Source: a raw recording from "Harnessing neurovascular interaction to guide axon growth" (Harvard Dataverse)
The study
The authors grow human brain endothelial cells (hCMEC/D3, unlabelled) with GFP-labelled human brain vascular pericytes in a collagen/hyaluronan hydrogel inside a microfluidic device, to make microvessels for spinal cord repair research.

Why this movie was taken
It is one of many stage positions recorded in a barrier assay, in which 4-kDa FITC-dextran is perfused through the gel, outside the vessels, with or without thrombin. The file name indicates static culture (read as grown without flow) and names no thrombin; day 5 and the identity of cells and dye come from the paper. The position was not chosen for content and need not contain a lumen; fields from one device may overlap. Grey is 488 nm fluorescence: GFP and dextran share this channel, and endothelial cells carry no label. Places that dye does not enter look darker than dye-filled surroundings. Single confocal plane, 59 frames, 61.1 s apart, 0 to 59.0 min, 0.82 µm/pixel (about 630 µm across). Time 0 is the first frame; perfusion onset and pump rate are unrecorded. Images are smoothed, shrunk and shown at one fixed contrast (gamma 0.7), without registration, so gel or focus drift can move cells or take them out of the plane. Horizontal seams are imaging artefacts.

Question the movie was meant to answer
How does dextran fluorescence change over time outside and inside any vessel lumens in this plane?

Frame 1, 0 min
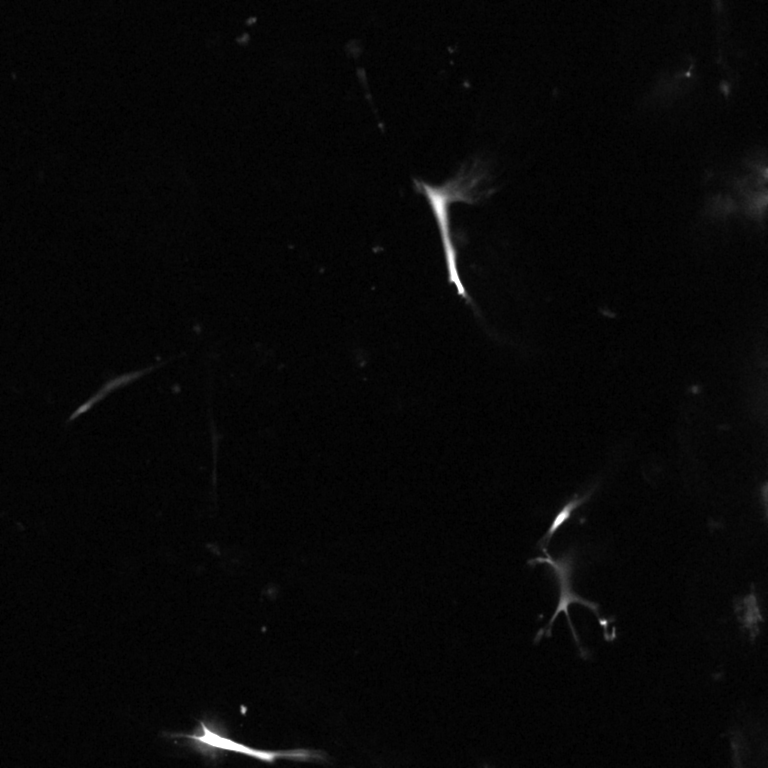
Human brain endothelial cells and pericytes share a collagen/hyaluronan gel here, where the endothelial cells can assemble into tubes and the pericytes settle along them. In brain capillaries generally, endothelial tight junctions hold back even small polar solutes, and pericytes help maintain that seal. The assay tests the seal from outside: 4-kDa dextran is small enough to move readily through the hydrated gel, so a closed endothelial wall should leave its lumen darker than the filling matrix, and a leaky one should let the lumen catch up.

At this moment the gel holds little or no detectable dextran, since the matrix between cells is almost black. The signal therefore comes mostly from GFP in scattered pericytes. They are alone or in small groups and well spread: some are spindles, one fans into fine protrusions at one end and trails a faint curved process from the other, and one sends out several branched arms, as pericytes gripping a fibrous matrix would. Hazy patches at one edge are probably cells above or below the plane.

The endothelium carries no label, so no lumen can be identified yet. The curved process might follow a vessel wall, but only dye arriving around an excluded space could support that.

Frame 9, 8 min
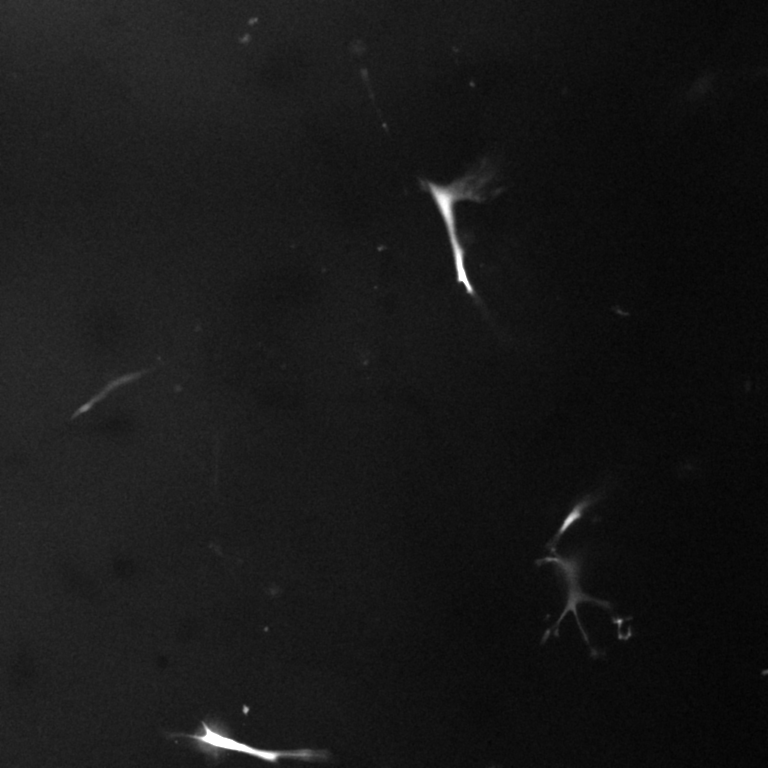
Dextran is now entering the matrix from the side nearest the lone curved spindle pericyte. The gel there starts to brighten at about 2 to 3 min and is still gaining dye at 8 min. The leading edge has already passed the branched pericyte, where the matrix looks nearly black but has begun to rise above its starting level. A small dextran could spread a few hundred micrometres in this time by diffusion alone, so the smooth gradient cannot show how much flow contributes.

From about 5 min, soft-edged dark patches stand out in the dye-bearing gel, several beside or below that spindle. Something there holds dextran back: unlabelled endothelial cell bodies, closed lumens or dense matrix are all possible. None shows a clear wall, so barrier function cannot yet be judged.

The pericytes keep their shapes while the gel carries them. By 3 min they have been pushed away from the dye source, by about 6 µm near it and 15 µm at the branched cell, and one spot near the far edge jumps tens of micrometres in the first minute. They then spring back: all move about 3 µm toward the source between 3 and 4 min and a little more by 8 min. The gel is probably stretching under the onset of perfusion and partly recoiling, which may also have carried the hazy edge patches out of view.

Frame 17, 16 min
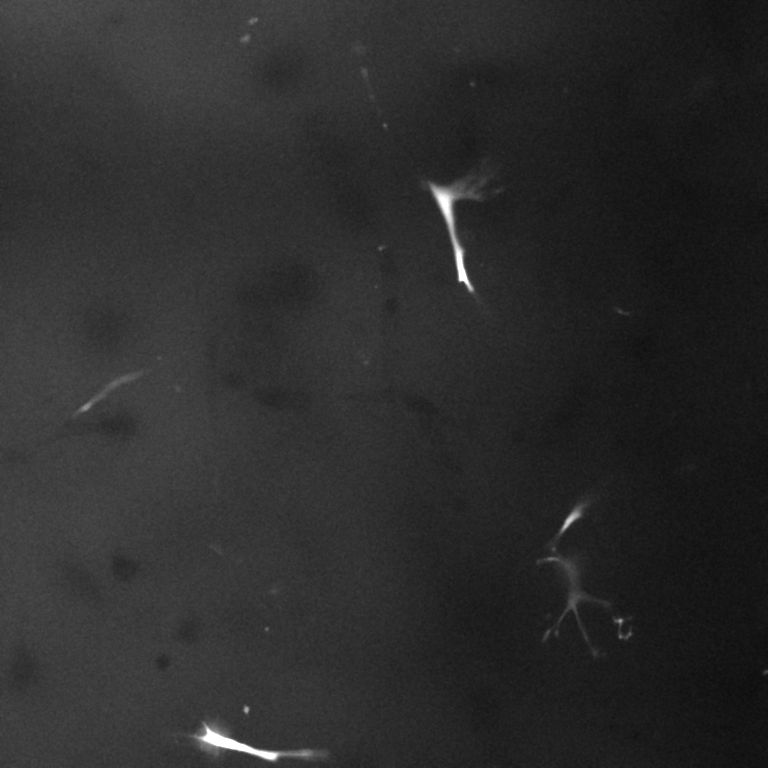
Dextran keeps filling the matrix, and its exclusion now reveals unlabelled structures. The gel on the source side brightens steadily without a plateau by 16 min. The matrix just beyond the branched pericyte, which was barely above black at 8 min, has roughly tripled but still holds only about a quarter of the source-side signal, so the gradient persists.

In mid-field, from about 11 min, dark patches resolve into a broken chain roughly 200 µm long, with swellings 15-20 µm thick joined by a much thinner link. The patch below the spindle pericyte also tapers into a tail. Such shapes fit elongated endothelial cells, perhaps joined end to end in a cord, better than pockets of dense matrix. The compact round patches are probably rounded cells or cross-cut processes. Intact cell bodies exclude dextran too, so darkness alone does not show a sealed lumen, and no wall encloses a measurable interior here.

The pericytes hold shape and barely shift, so the early gel movement has largely settled. No excluded space has appeared along the fan-shaped pericyte's curved process, so nothing yet supports it following a vessel.

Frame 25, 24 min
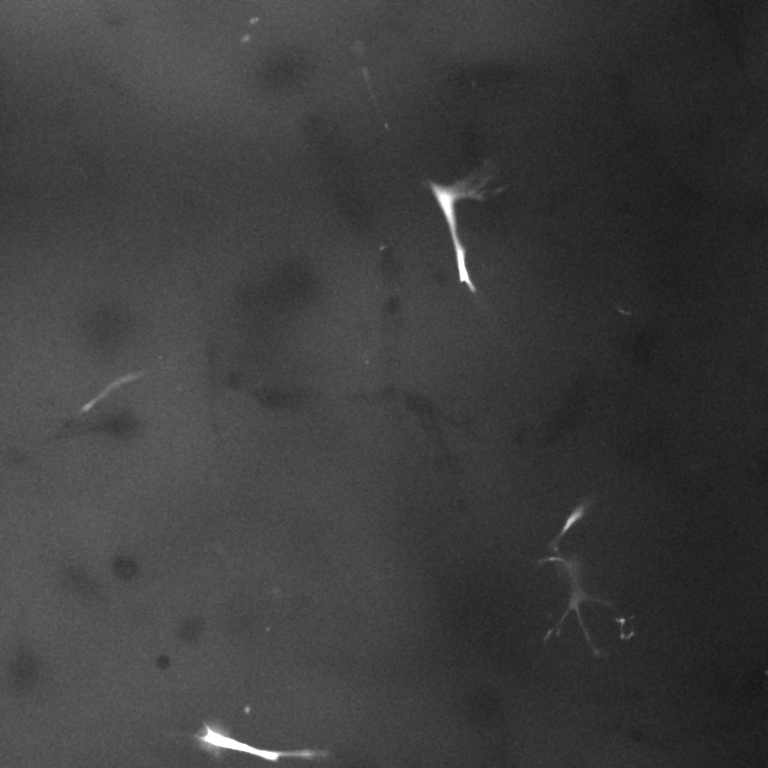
Dextran keeps loading the matrix without a plateau, and the dye reaching farther into the gel now shows more of the unlabelled cells. The mid-field chain continues past its former end as a fainter tail curving toward the branched pericyte, about 250 µm in all, and a beaded arm running down from near the fan-shaped pericyte appears to meet it. Endothelial cells joined in a branching cord would look like this. The cord has probably not grown; rising dye contrast is exposing cells already there, and an elongated patch emerges the same way beyond the chain.

One round patch roughly 20 µm wide, on the source side, looks mottled, darkest along one side and only slightly paler within. It has no continuous dark wall around a clear centre, so a rounded cell with an uneven interior explains it better than a small tube cut across. Its signal relative to the gel stays near two-thirds from 8 to 24 min, so it is not catching up with the dye outside; the faint signal within it is probably mostly out-of-focus dextran.

The pericytes hold their shapes with only slight displacement.

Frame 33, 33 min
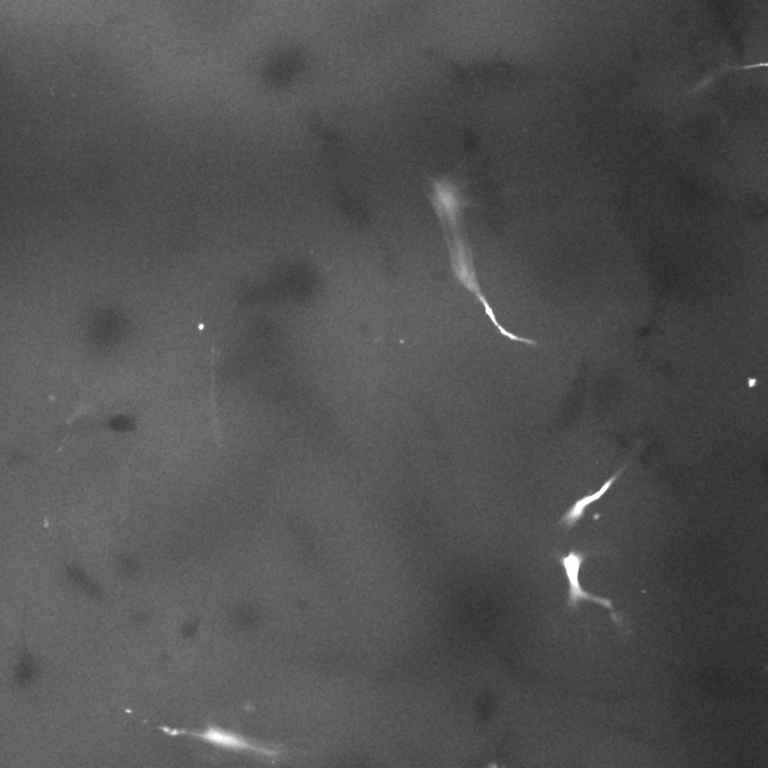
The tissue is being sampled at a different depth, so most of this interval's change is not cell behaviour. Between about 26.5 and 28.5 min, all pericytes change appearance together: the fan-shaped cell's fine protrusions and body blur while its curved process sharpens, the branched cell's body brightens, and another process appears near the far edge. Gel or focus drift explains this better than cells remodelling together; shapes then hold to 33 min.

Most of the mid-field chain fades with the shift, showing that it occupies limited depth, not that it came apart. The mottled round patch blurs and loses about a third of its contrast, and a smaller round patch nearly disappears, which favours rounded cells over tubes running through depth, though a tilted tube remains possible. A thin line near the curved spindle turns from dark to bright during the same shift, so it cannot count as a lumen filling.

On the far side, the elongated patch beyond the chain sharpens into a tapered shape, probably an unlabelled endothelial cell now nearer the plane. Dextran also continues to gain there, but part of the brightening comes as a step with the depth change, so intensities across it are not strictly comparable. No walled lumen is resolved.

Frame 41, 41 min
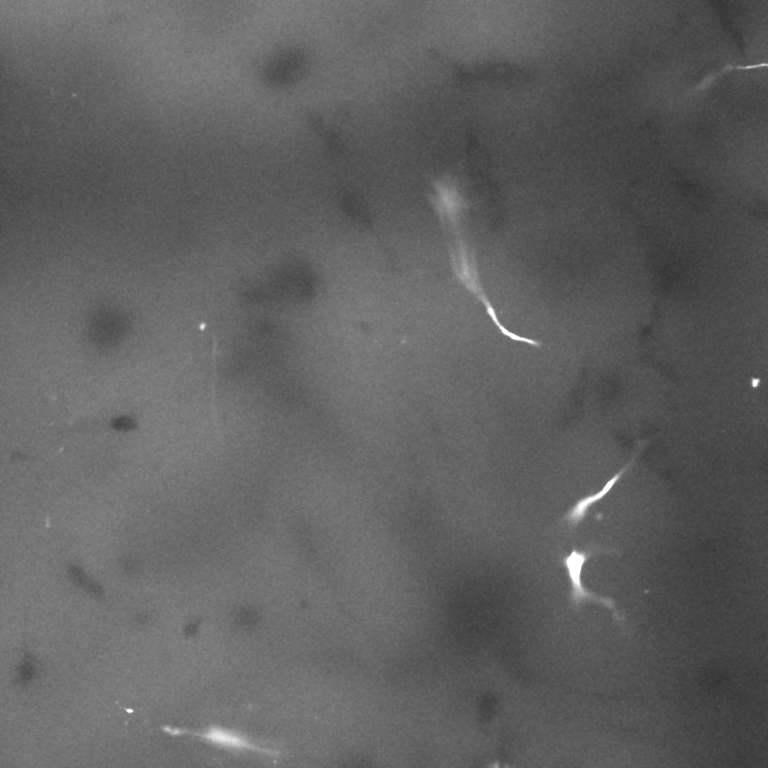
Dextran continues to load the matrix on both sides of the field, so the gel has not equilibrated by 41 min, and the far side still lags. As the gel brightens, unlabelled bodies that came into view with the depth change become easier to see: a dark elongated patch, roughly 75 µm long, lies along the far side of the fan-shaped pericyte's body, and a beaded strand lies on its other side. These could be endothelial cells lying near the pericyte, but its body is out of focus, so contact is unproven. Neither shows paired walls around an interior.

A slow depth change probably contributes too. The tapered patch beyond the former chain fades, as do fine bright strands on the source side, while the branched pericyte regains a faint upper arm, more likely coming into view than newly extended. The tapered patch's fading should therefore not be read as dye leaking into a cell. Cells on the far side move only about 2-3 µm, and more than those nearer the source, which suggests slight residual gel stretch.

Most compact dark patches keep the same darkness relative to the gel, but without a resolved lumen this shows only dye exclusion, not an intact barrier.

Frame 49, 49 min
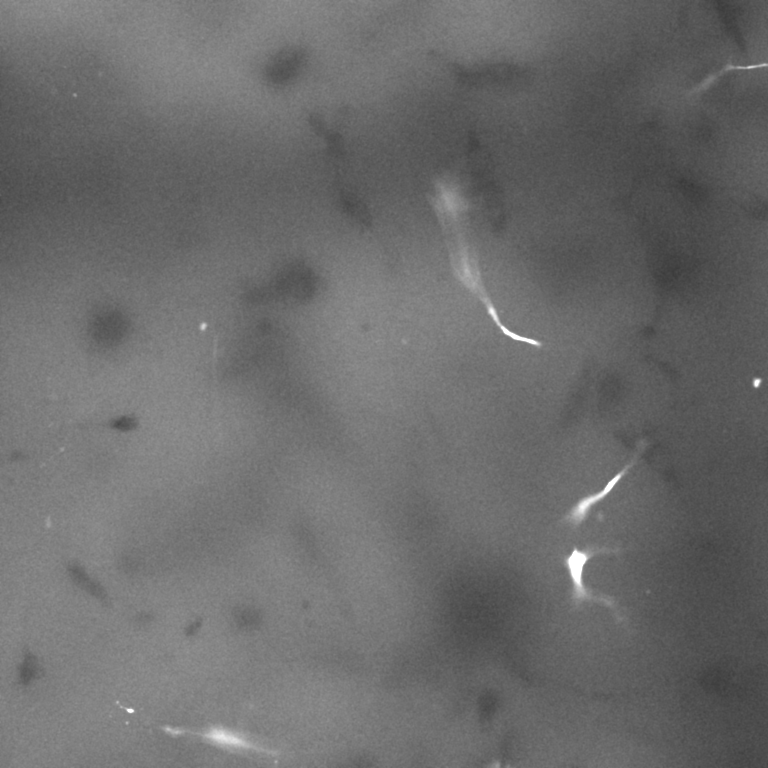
Membrane-bounded cells remain the best explanation for the compact dark patches, because they stay darker than the gel while dextran rises modestly around them. A 4-kDa dextran should cross a 20-µm pocket of ordinary gel in seconds to minutes, so slow diffusion cannot explain contrast lasting this long. Very dense matrix could still hold less dye, but intact cell bodies fit better. Closed lumens would persist too, yet no patch shows walls around an interior.

The broad dim band on the source side also gains a little signal. Its blurred edges could come from dye-poor structures outside the plane, so its brightening is not evidence of a lumen filling.

The pericytes show no clear remodelling. The branched cell's upper arm sharpens slightly as its lower arm dims, and far-side cells shift only 1-2 µm, which suggests continuing slow gel or focus drift. The far side remains dimmer, so the matrix has still not equilibrated.

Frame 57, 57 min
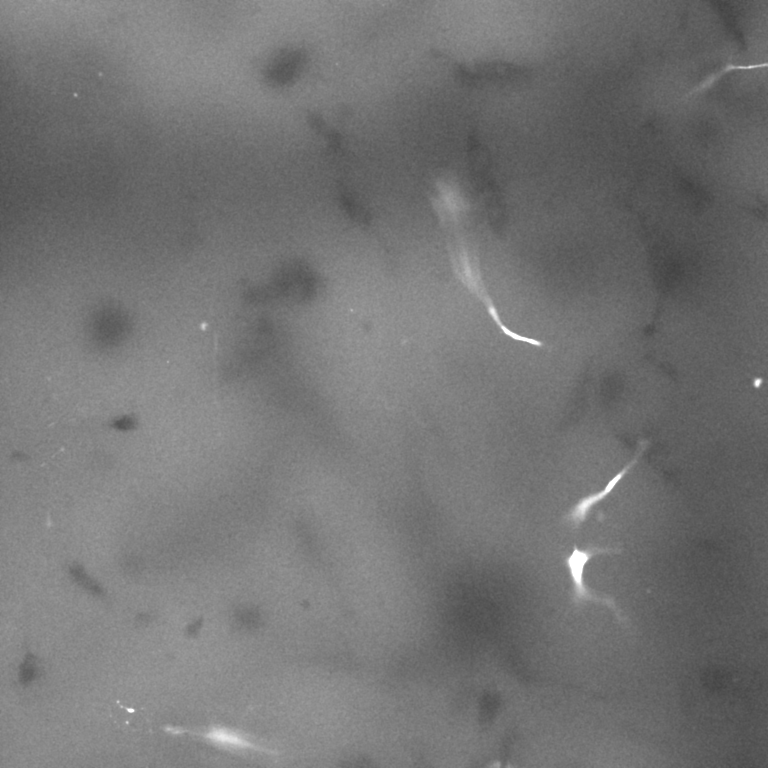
Dextran is still loading the matrix, but unevenly in pace. On the source side the rate has fallen to about half of its early value, as expected when local concentration approaches that of the supply, though the supply itself is unrecorded. The far side started later and is still gaining at least as fast as it did at 8-16 min, adding roughly 16% in these eight minutes against 9% near the source. It remains dimmer, at a little under 60% of the source side, so the gel still holds a gradient near the end of the recording.

The compact dark patches keep their size and contrast, so the unlabelled cells they probably represent show no sign of swelling, rounding up or filling with dye. On the far side, the thin beaded strand is a little clearer. The bright process beside the branched pericyte ends next to dark patches along this strand, where a pericyte could be touching endothelial cells. A single plane cannot prove contact, and the slight sharpening fits slow focus drift better than growth. Small beads beyond the tip of a source-side spindle also sharpen as that cell's body stays blurred, which fits the same drift.

The pericytes otherwise hold their shapes. With no walled lumen resolved, this field reports dextran entering the matrix and being excluded by probable cells, but not whether any vessel barrier is tight or leaky.

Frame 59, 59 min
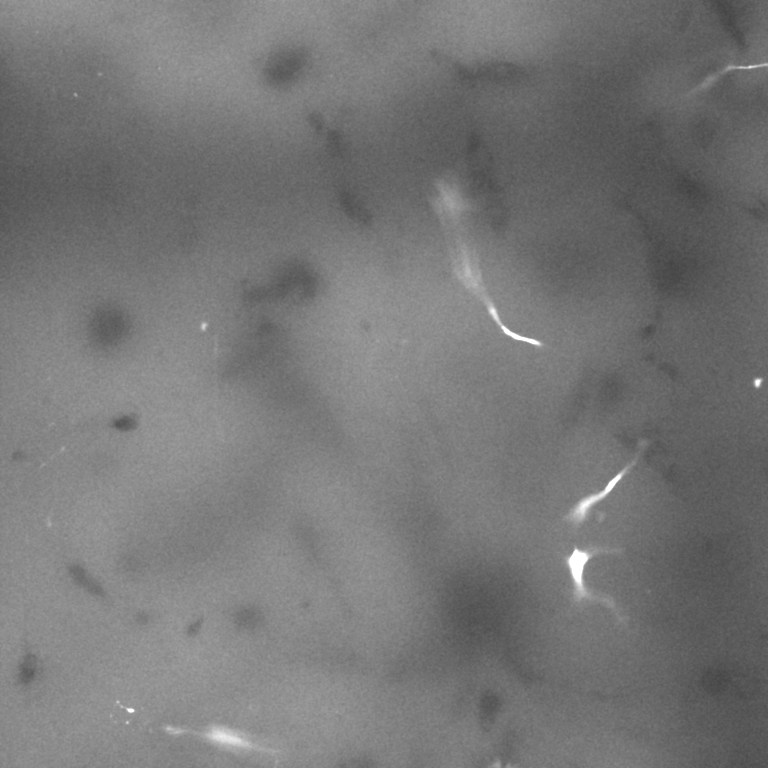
The cells show no clear change in these last two minutes, but the matrix is still loading. Dextran rises by about 2% on the source side and 3% on the far side, small steps that continue the pace of the preceding minutes, so the recording ends without a plateau. The far-side matrix remains dimmer, so dye has not evened out across the gel.

The compact dark patches, probably unlabelled endothelial cells, still exclude dye, and the pericytes keep their bodies and processes in place. Slight changes in the sharpness of the far-side beaded strand fit small focus differences better than cell movement.

For the assay, this position therefore gives a dextran curve for the matrix outside vessels but no matching curve for a lumen. Lasting exclusion shows that something, most likely intact cells, keeps dye out for most of an hour; it does not show that endothelial junctions seal a vessel.

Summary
Human brain endothelial cells and pericytes share a hydrogel loaded from outside with 4-kDa dextran, so whatever keeps dye out stands out dark. At 0 min the matrix was nearly black and signal came mainly from GFP in spread pericytes. Dextran entered from one side at about 2-3 min, began to reach the branched pericyte's surroundings by 8 min and was plain there by 16 min. By 49-57 min loading on the source side had slowed to about half its early rate, while the far side, still dimmer at 59 min, kept gaining. Diffusion could account for much of this spread; the contribution of flow is unknown.

Dye progressively exposed unlabelled structures, including a mid-field chain about 200-250 µm long, probably endothelial cells. Between about 26.5 and 28.5 min the sampled depth changed, and most of the chain left the plane. Compact patches kept excluding dye to the end, as intact cells would. Early gel movement carried pericytes away from the dye source for about 3 min and then partly back. They showed no clear remodelling, although the depth change limits comparison of their shapes. The gel thus loaded around probable living cells, but no walled lumen was resolved.

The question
The movie answers this partly. Outside, matrix fluorescence rises from near black (0 min), through a one-sided gradient (16 min), to a brighter but still uneven field (33, 49 and 59 min), slowing near the source but still rising everywhere at the end, with no plateau. Relative to the source side, the far side climbs from about an eighth at 8 min to a little under 60% at 57 min. The depth shift at 26.5-28.5 min means intensities before and after it are not strictly comparable, and out-of-focus dye also contributes.

Inside, there is no answer. No frame shows paired walls around an interior; the mottled round patch on the source side had no continuous rim and faded with the shift. Most dark patches kept a nearly constant fraction of the surrounding signal at 33-59 min, so they were not catching up with the gel. The few that faded fit focus drift. Lasting darkness fits cell bodies as well as closed lumens, so neither tightness nor leakage can be inferred.

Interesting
1. The process beside the branched pericyte ends next to dark patches on a beaded strand roughly 200 µm long (49, 59 min). This could be a pericyte contacting an endothelial cord. Confidence is low to moderate for proximity and low for contact. Test with CD31 or VE-cadherin staining and z-stacks.

2. Several broad, soft-edged dark regions, tens of micrometres wide, persist among the compact patches. Other static fields show broad dark regions too, in different places, so a fixed optical shadow is unlikely. They could be out-of-plane cell clusters, vessels or dense matrix. Confidence is high that dye signal is reduced there, low about the cause. Test with dye-filled z-stacks, endothelial and nuclear labels, and collagen reflectance.

3. The side-to-side gradient survives about 55 min after dye arrives, which diffusion alone could explain. This dextran diffuses at about 135 µm²/s in solution and slightly slower in cell-free collagen gel (PMC3842966), so crossing 630 µm takes roughly 50 min, longer if the supply is still rising or dye spreads on beyond the field. Before the depth shift, a diffusivity near that value fits the farther part of the field, but the source-side third evens out faster than it predicts. Flow, dye entering from other depths or shading at that edge could explain this. Confidence is moderate that the profile is flatter there, low about its cause. Test with cell-free gels, flat-field correction, photobleaching recovery and a monitored inlet concentration.

